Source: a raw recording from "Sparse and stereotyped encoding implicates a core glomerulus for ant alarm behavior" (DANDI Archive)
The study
The authors image odour-evoked calcium signals in the antennal lobe, the brain's first smell centre, of living clonal raider ants (Ooceraea biroi). They ask how alarm pheromones are represented across glomeruli and how alike this is between individuals; general odorants and a paraffin oil control are also tested.

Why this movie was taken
It is one of many recordings, from the general odorant experiment (subject ant3-m10-d6-y2022, a 55-day-old worker). Olfactory sensory neurons express GCaMP6s (ObirOrco-QF2, 15xQUAS-GCaMP6s), brighter when calcium rises. Ethylpyrazine (48%) is given from 2.3 to 7.3 s. Right antennal lobe; up is lateral, right is anterior, though the picture may be rotated or mirrored. Two-photon volumes, about 1.2 s apart, 0 to 47.18 s (40 frames). Left: fluorescence, maximum projection of 8 of 33 planes (35-140 µm deep, 15 µm apart), dim planes brightened. Right: largest dF/F among those planes over the first two volumes, black 0% or less to white +276%; falls are not shown. Depth is lost in projection. Sideways shifts were cancelled, but depth drift and bleaching were not corrected; movement can cause speckle, patches or bright edges. Pixels 0.385 µm; each panel about 148 µm wide.

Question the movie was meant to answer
Does fluorescence in the antennal lobe change around the odour pulse, and if so where, when and for how long?

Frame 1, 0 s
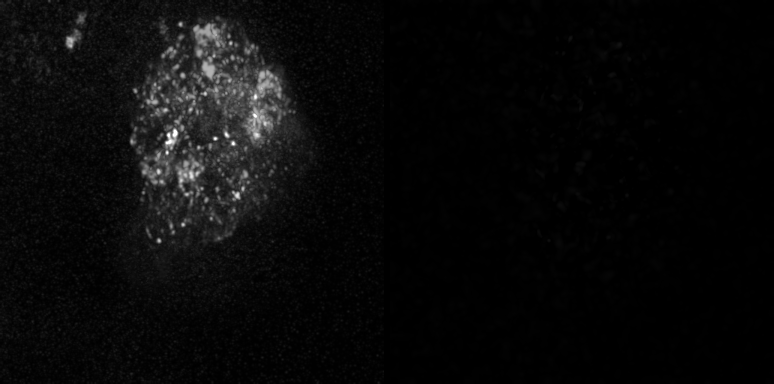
The olfactory sensory neurons are at rest, with no odour yet and their axons in the right antennal lobe holding baseline calcium. Their cell bodies lie in the antenna, and their axons run in through the antennal nerve to end in glomeruli, the balls of synapses where they contact projection neurons and local interneurons. In insects generally, neurons sharing a receptor converge on the same glomerulus, so an odour becomes a spatial pattern; clonal raider ants have roughly 500 glomeruli. Because GCaMP6s is driven by Orco, the co-receptor of odorant receptors, the signal reports calcium in the sensory axons, the input to the lobe rather than its output.

The resting lobe is an oval of dense puncta, probably axon swellings and terminals, with several brighter clumps that may be single or overlapping glomeruli. This brightness reflects reporter amount as well as calcium, so a bright clump need not be active. The dF/F map is almost black, with faint specks of noise or slight movement, as expected since this volume is half of its own baseline.

Ethylpyrazine will test which glomeruli have receptors tuned to it. A selective response should light compact spots soon after 2.3 s, with decay slowed by GCaMP6s itself.

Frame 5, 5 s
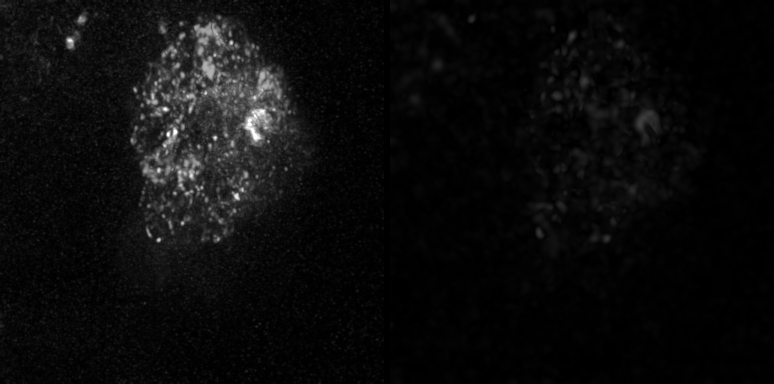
Ethylpyrazine is now probably driving one small group of sensory axons on the lobe's anterior side. No clear change there precedes the pulse; a hook-shaped patch about 10 µm across then emerges at about 3.6 s and strengthens by 5 s, while the same clump brightens in raw fluorescence. Its size fits one glomerulus. The underlying chain is probably odorant opening receptor-Orco channels in the antenna, spikes travelling down the axons, and calcium entering their terminals, where it would promote transmitter release. The build-up over two volumes could reflect sustained firing, odour arrival and slow GCaMP6s kinetics. The hook may mean that terminals crowd the glomerular rim, but that is a guess.

Fainter speckle elsewhere appears abruptly around 2.4 s, including outside the lobe. This is the first volume that is not part of its own baseline, so noise alone would step up here, and the resting puncta also rearrange slightly, so the speckle is probably noise plus tissue movement rather than odour input. A rounder central patch appears then too but fades by 5 s, so it is ambiguous.

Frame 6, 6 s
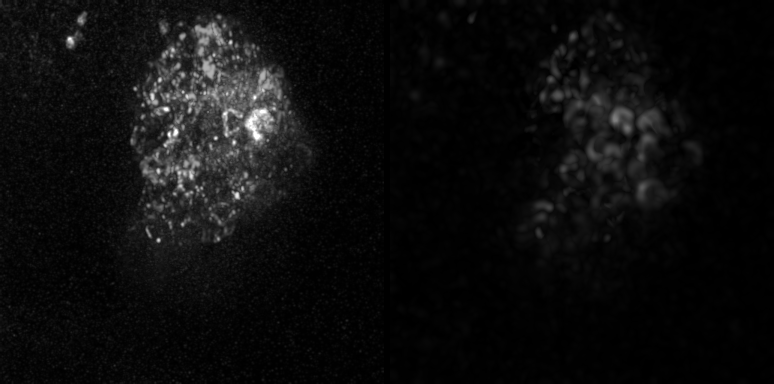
Ethylpyrazine input has spread from one glomerulus to a cluster, so the earlier picture of a single small responding group was only the leading edge of a broader response. Late in the pulse, several rounded or crescent-shaped patches, about 8-12 µm across, appear within one volume across the central and anterior lobe. The strongest lies just posterior to the early hook, which persists and fills out. In raw fluorescence, a new outlined profile appears beside the bright clump and a faint ring at the anterior edge, which favours calcium entry over shifting puncta. Several rims are brighter than their centres, consistent with sensory terminals crowding the rim, as in honeybee glomeruli.

The early glomerulus may receive the most sensitive neurons, with weaker-affinity receptors recruited as odour builds up at the antenna; depth drift could also contribute. Small spots along the posterior and lateral margins, partly present already, remain probable movement.

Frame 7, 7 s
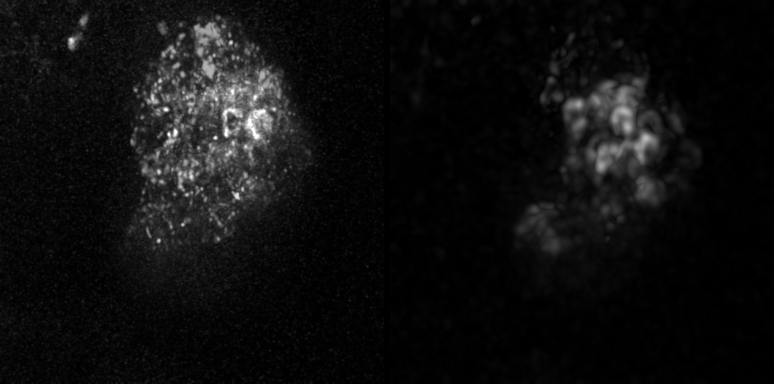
Ethylpyrazine input is still building as the pulse ends, and it now dominates the central lobe. The glomerulus just posterior to the early hook stays among the strongest and its rim brightens in raw fluorescence. Neighbours on its lateral, posterior and medial sides strengthen together, some merging in projection. Such a broad pattern fits this high concentration probably engaging many receptor types, with continued firing and calcium building up in the terminals.

The first-responding hook glomerulus is overtaken rather than switched off. Its arch dips only slightly and its raw fluorescence stays close to its level at 6 s, so its axons probably still hold raised calcium while their neighbours catch up. The hook was already one of the brightest clumps at rest, which may leave it less room for a proportional rise. The small dip could be early adaptation, inhibition of the terminals or a slight depth shift.

A fan-shaped patch about 20 µm wide has also appeared at the posterior-medial margin, where I had called small spots probable movement. Its breadth and smoothness make a response from deeper glomeruli or axons possible, though movement remains an alternative. The posterolateral speckle is little changed and, with no matching smooth rise, is still probably movement.

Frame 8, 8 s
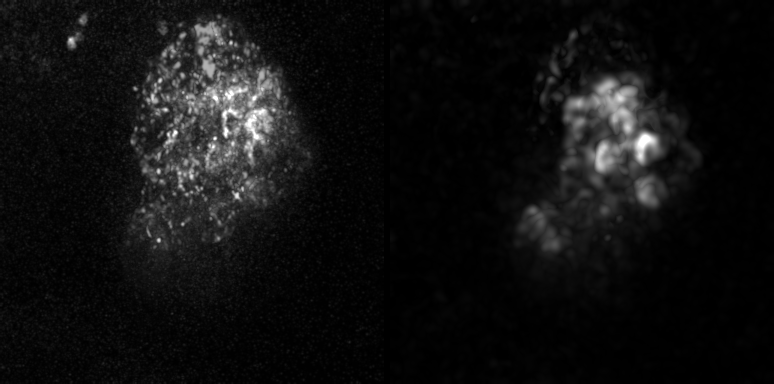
Ethylpyrazine input is still growing across the lobe, although the valve closed about a second ago, and its ranking changes because some glomeruli gain calcium faster than others. The glomerulus just medial to the early hook has become the strongest, a thick bright crescent. Its posterior neighbour sharpens into a crescent, and a rounder glomerulus farther medially also strengthens, with a matching haze in raw fluorescence. Small lateral patches rise too. The previous leader, just posterior to the hook, keeps brightening and its outlined profile stays clear in raw fluorescence, but it is overtaken. The hook also regains a little strength, though it looks faint beside its neighbours.

Lingering odour or continued firing could carry calcium past the pulse. The different rates of rise may mean that receptor types differ in affinity or adapt at different speeds, or that interneurons restrain some terminals more than others. Since no main responder clearly falls in this step, a depth shift is not needed to explain the new order.

The posterior-medial fan persists in place and brightens, which modestly favours a real response there over brief movement, though not over lasting drift.

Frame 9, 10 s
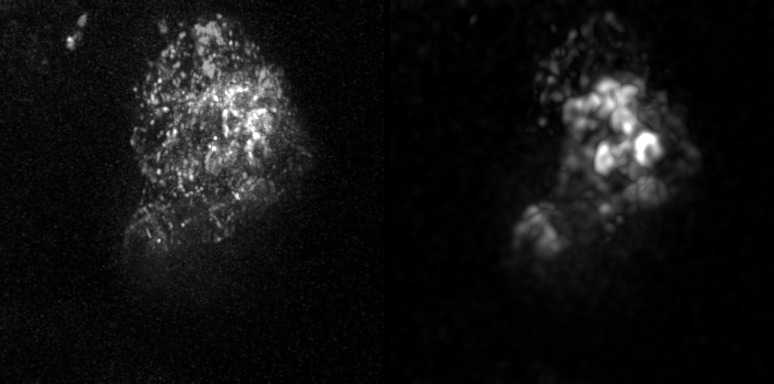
Ethylpyrazine input is still growing more than two seconds after the valve closed. The thick crescent glomerulus and its posterior neighbour both brighten and fill out, the lateral cluster strengthens and partly merges, and the central lobe also brightens in raw fluorescence. Slow GCaMP6s decay can prolong a signal but cannot by itself produce this further rise, so the sensory axons are probably still firing and admitting calcium. Odour lingering in the air or antennal sensilla after such a concentrated pulse could sustain this. The broad cluster also began nearly 4 s after the valve opened, so if part of that lag was odour transit, the pulse would leave the antenna late too.

Most active glomeruli keep their positions and outlines, so this step looks like a shared rise. The rounder medial glomerulus is the exception: it dims and looks more divided, through adaptation, local inhibition or depth drift.

The posterior-medial fan brightens and broadens, with a clearer outline in raw fluorescence, which strengthens the case for a response there. Renewed lateral speckle, however, suggests some tissue movement continues.

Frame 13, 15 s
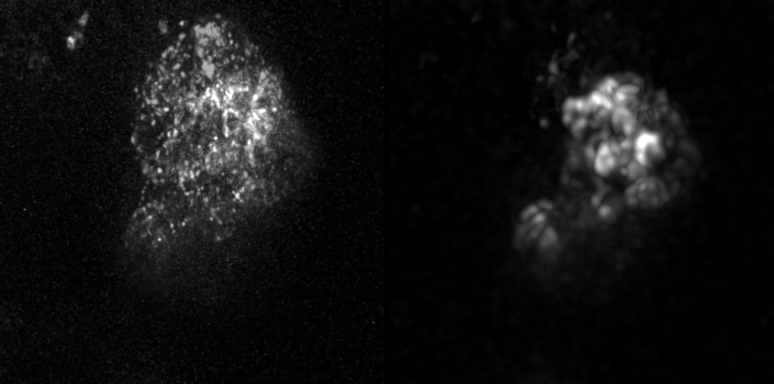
Ethylpyrazine input has stopped growing and is holding near a plateau, about a tenth below its peak nearly eight seconds after the valve closed. The thick crescent glomerulus ends the interval strongest among the large glomeruli, though its brightest part has thinned and its posterior neighbour briefly overtook it at 13 s before dimming. The glomerulus just posterior to the hook, which led at 6-7 s, has lost about a fifth of its peak, whereas a small clump in the lateral cluster has strengthened in both dF/F and raw fluorescence. GCaMP6s decay alone would probably have lowered the whole pattern more over five seconds, so calcium entry probably continues in many sensory axons, roughly balancing extrusion. Odour retained around the sensilla or slowly closing receptor channels could sustain this, and in fruit flies strong pulses do keep sensory neurons firing after the odour ends (PMC4994068).

The same glomeruli remain active in largely stable positions, so the central map is probably a durable odour response rather than passing movement. The posterior-medial fan dims by 13 s, then partly returns divided into several lobes, possibly separate small glomeruli. Its brief loss, alongside shifting faint profiles nearby, more likely reflects a depth shift than input switching off and on. Lateral speckle has declined, again consistent with movement there.

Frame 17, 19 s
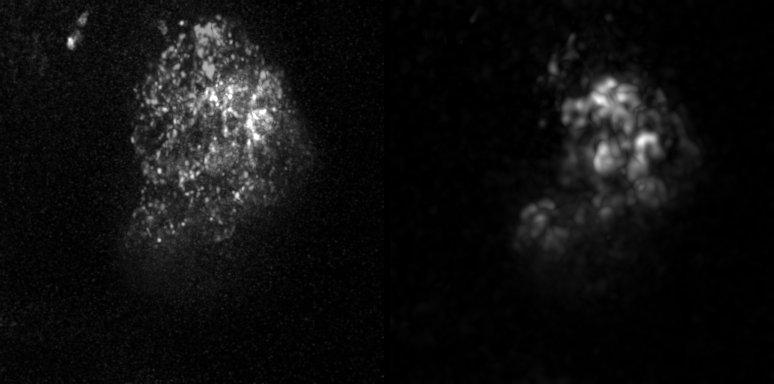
Ethylpyrazine input has tipped from plateau into slow decline, about 12 s after the valve closed. Over three to four volumes the crescent glomerulus thins to a narrower arch, and the lateral cluster dims, most clearly at its posterior end. The posterior neighbour of the crescent fades less, so the two are now closer in strength. The sensory axons are probably firing less as odour leaves the sensilla or their receptors adapt, letting pumps and exchangers clear calcium faster than it enters. The fall seems too gradual for GCaMP6s decay alone, so some entry probably continues.

The active glomeruli mostly keep their places, which favours fading input over a wholesale depth shift. Their uneven loss could reflect receptors with different affinities losing the odour at different times, and bleaching alone would not readily explain it. The posterior-medial fan fades too, especially its more medial lobe, but its outlines keep changing, so drift may contribute there.

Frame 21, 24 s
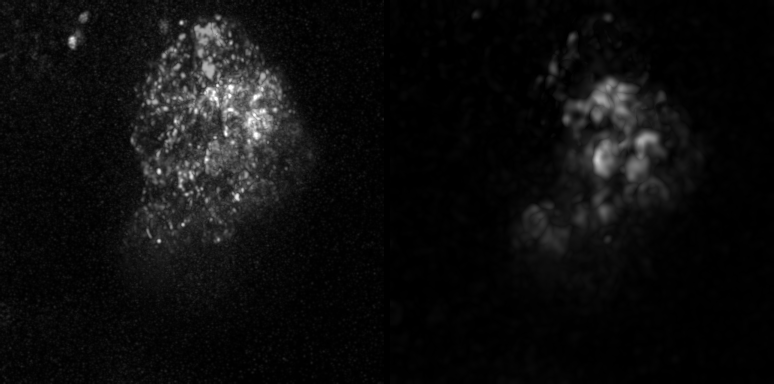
Ethylpyrazine input keeps declining, yet sensory axons in the same central glomeruli still hold raised calcium about 17 s after the valve closed, at roughly half the peak. The crescent glomerulus loses strength steadily from 19 to 22 s and then changes little, so its posterior neighbour, which fades less, is the strongest from about 21 s. The lateral cluster dims more unevenly, with its most lateral lobe still bright at 23 s and weaker at 24 s. Receptors that bind the odour more tightly, or adapt less, probably keep some axons firing longer, so the map of relative input changes as it fades. Slow bleaching would not readily produce this change of rank.

The small patch just medial to the crescent wavers but ends about as strong as before, while the rounder glomerulus beyond it brightens briefly at 21 s and again at 23 s before fading to a faint ring. Such reversals between volumes more likely reflect small depth shifts than renewed input. The posterior-medial fan has dimmed to faint outlines, consistent with fading input there too, though drift may add to it.

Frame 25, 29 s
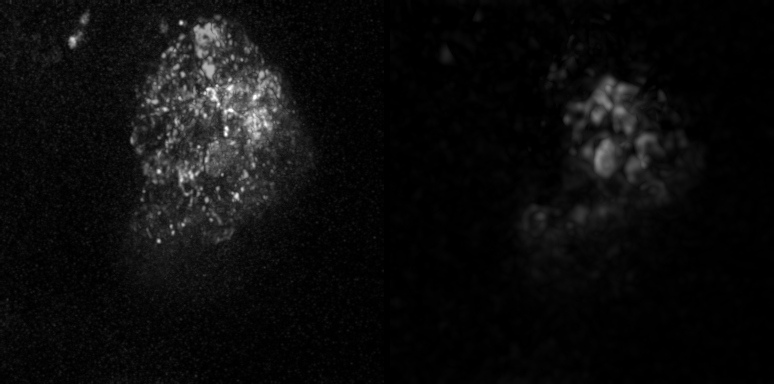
Ethylpyrazine input is still draining slowly from the lobe, but unevenly, and many sensory axons keep calcium above baseline about 22 s after the valve closed. The posterior neighbour of the crescent glomerulus flares briefly at 25 s, then dims but stays the strongest. By 29 s its bright rim has evened into a smoother oval. The lateral cluster loses comparatively little, while the medial glomeruli and the posterior-medial fan fade towards faint outlines. The most persistent axons probably carry receptors that release the odour slowly or adapt least, while pumps and exchangers return the others towards rest.

The 25 s flare is probably not renewed odour drive: the crescent and the patch medial to it dim in the same volume, and the rounder medial glomerulus brightens only briefly. Such opposite, short-lived changes better fit a small depth shift, which may also explain the smoother oval. The decline across several volumes is more likely to be biological, though drift or bleaching could add to it.

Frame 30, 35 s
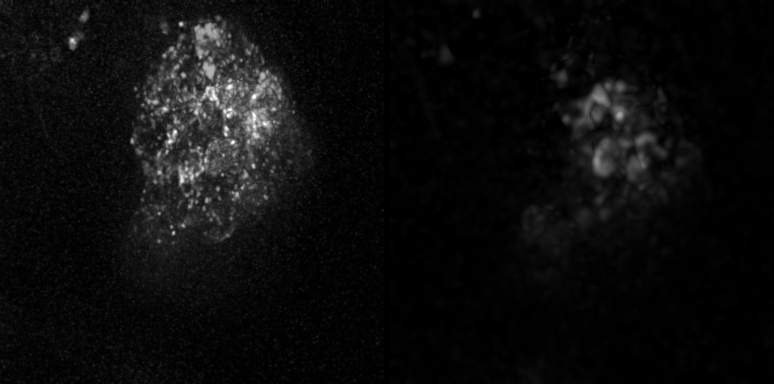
Ethylpyrazine input keeps ebbing, but some sensory axons still hold calcium above baseline about 28 s after the valve closed, at roughly a third of the peak. The crescent glomerulus and its posterior neighbour waver and end only somewhat dimmer, whereas the posterior-medial fan shrinks to a faint ring. Such slow loss is hard to explain by GCaMP6s decay alone, so the central axons probably still admit some calcium, perhaps driven by odour retained around the sensilla.

The posterior neighbour regains a bright posterior rim at 30 s, so its smooth oval at 29 s was passing, probably a small depth shift rather than calcium evening out across the glomerulus.

The lateral cluster now thins and breaks up, while a compact spot sharpens at its medial edge from about 31 s and persists. At roughly 4-5 µm, the spot is smaller than the responding glomeruli, and it lies on the rim of the glomerulus that led at 6-7 s. It is therefore probably a swelling or tight clump of axon terminals that already responded to the odour. Its raw fluorescence never came back to rest and is now rising slightly as its surroundings fade. Calcium lingering or slowly rising there, or a local depth shift, could make it stand out.

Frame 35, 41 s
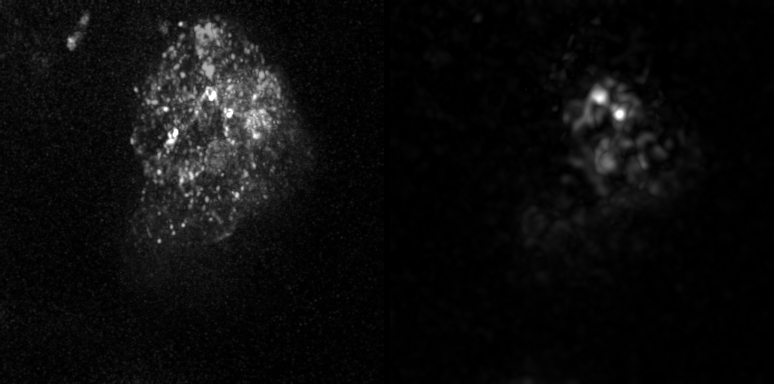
Ethylpyrazine input keeps ebbing from the central glomeruli, but unevenly. The crescent glomerulus holds until about 38 s, then falls to a weak, broken outline. Its posterior neighbour dips at 40 s and recovers by 41 s, with its brightness now more central and patchier, while the posterior-medial fan is nearly gone. About 34 s after the valve closed, the crescent's sensory axons probably admit little extra calcium as odour clears and pumps catch up, whereas some neighbours stay raised.

Two compact spots do the opposite. The one noted at 31 s, on the rim of the glomerulus that led early, intensifies, and a second, slightly larger spot condenses just posterolateral to it by 39 s, at a lateral clump that was already strongly active around 15 s. Both persist and match clumps brightening in raw fluorescence. A third clump, farther posterior and medial, brightens in raw fluorescence without a clear dF/F rise, because it is regaining the brightness it had at the start.

That return, with puncta elsewhere again close to their starting arrangement, suggests the tissue is settling back rather than drifting steadily away. A slow calcium rise in a few axon swellings is therefore at least as likely as a local depth shift. Neither shows renewed odour drive, since the main glomeruli do not rise with them.

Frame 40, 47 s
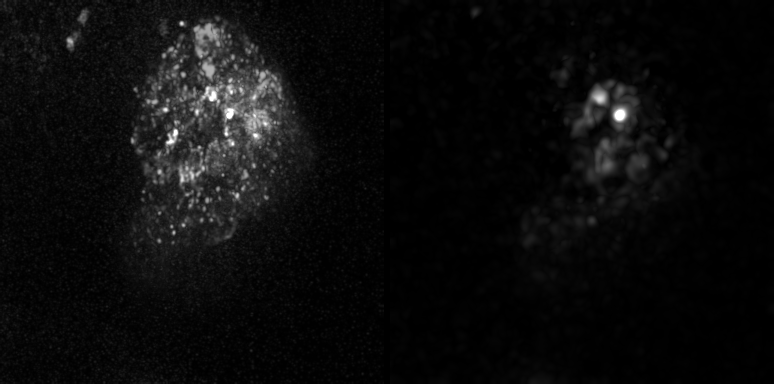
Ethylpyrazine input has stopped declining clearly and lingers as a low tail, so the sensory axons have not returned to baseline when the recording ends, about 40 s after the valve closed. Leaving out the compact spots, the central and lateral responding region keeps about a quarter of its peak rise and is nearly flat from about 42 s. The crescent glomerulus is reduced to broken traces under a tenth of its peak, whereas its posterior neighbour wavers but still keeps about a third. The small patch just medial to the crescent also persists weakly and shows a rounder outline at 47 s, probably a remnant seen at a slightly different depth rather than new input. The slow tail probably reflects lingering odour and gradual calcium extrusion, with drift altering its shape.

The compact spot first seen at 31 s keeps brightening and widens to about 5 µm, and its clump fills out in raw fluorescence, while the spot posterolateral to it dims slightly. Calcium accumulating in one axon swelling or a local depth shift could do this, and the movie cannot decide between them; renewed odour drive would be expected to lift the whole glomerulus.

Overall, this movie supports a broad central response that outlasts the pulse by tens of seconds and is incomplete in its recovery at the end.

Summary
Olfactory sensory neurons carry odour information from the antenna to glomeruli in the antennal lobe, and GCaMP6s reports calcium in their axons there. At rest (0 s) the axons show almost no change from baseline. During the ethylpyrazine pulse, one anterior glomerulus-sized patch responds first (about 3.6-5 s), then a central and anterior cluster joins by 6-7 s, probably as more receptor types are engaged. Input keeps growing until about 10 s, after the valve closes at 7.3 s; the early responders are overtaken rather than switched off. A crescent-shaped glomerulus leads for most of 8-15 s, around a plateau, while a posterior-medial group also brightens. From about 16-19 s the response declines unevenly, and the crescent's posterior neighbour is the strongest large glomerulus from about 21 s. The rise is near half its peak at 24 s, a third at 35 s and a quarter at 42-47 s, when it has levelled off. Odour probably lingers at the sensilla while the axons slowly clear calcium. Two compact spots, on sites that had already responded, brighten after 31 s, through a local calcium rise or a depth shift; they do not show renewed odour drive.

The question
The movie answers this well for whether and where fluorescence rises, less so for how long. It rises during the pulse, from about 3.6 s, mainly in central and anterior glomeruli, with a probable posterior-medial group. The 0 s and 7 s frames show the onset, 15 s the plateau after the pulse, 29 s the partial decline and 47 s the remnant. The central response outlasts the pulse by more than 30 s and has not fully recovered at the end. Its true endpoint is unknown because recording stops, depth drift and bleaching are uncorrected, the baseline is only two volumes, and falls are hidden. An ethanol trial in the same ant gave only scattered, mostly brief spots and no such cluster, so the broad response is unlikely to be movement or air flow alone. A second ethylpyrazine trial again lit the anterior hook region first, but there it stayed the strongest, so the rank of glomeruli is not fixed. The paraffin oil control is not shown here.

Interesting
1. The sensory axons keep gaining calcium for over two seconds after valve closure, then decline with half lost only about 15 s after the peak, far slower than GCaMP6s itself (half-decay about 0.4-1.8 s in mouse cortex, PMC4177405). Odour retention or slow receptor shut-off could explain the tail, and in fruit flies strong pulses keep sensory neurons firing after the odour ends (PMC4994068); a lag in odour delivery could explain part of the late rise. I am fairly confident of the persistence but not its cause. Measuring odour with a photoionisation detector, recording from sensilla and lowering the concentration would help.

2. Glomeruli rise and fade at different speeds: the hook starts first, the crescent peaks highest and empties most, and its posterior neighbour keeps about a third of its peak. Receptor affinity, adaptation or local inhibition of terminals could make timing part of the odour code. Confidence is moderate to low because drift and a bright resting baseline, as in the hook, also alter rank. Repeated trials, dose series, depth-corrected tracking and GABA receptor blockers would test it.

3. Several responding glomeruli have brighter rims than centres, which suggests that sensory terminals crowd the periphery, as in most honeybee glomeruli (PMC3807565). Confidence is moderate, since projection and slight movement can also create rims. Single-plane imaging at higher resolution, with synapsin and sensory axon co-labelling in fixed brains, would show the arrangement.

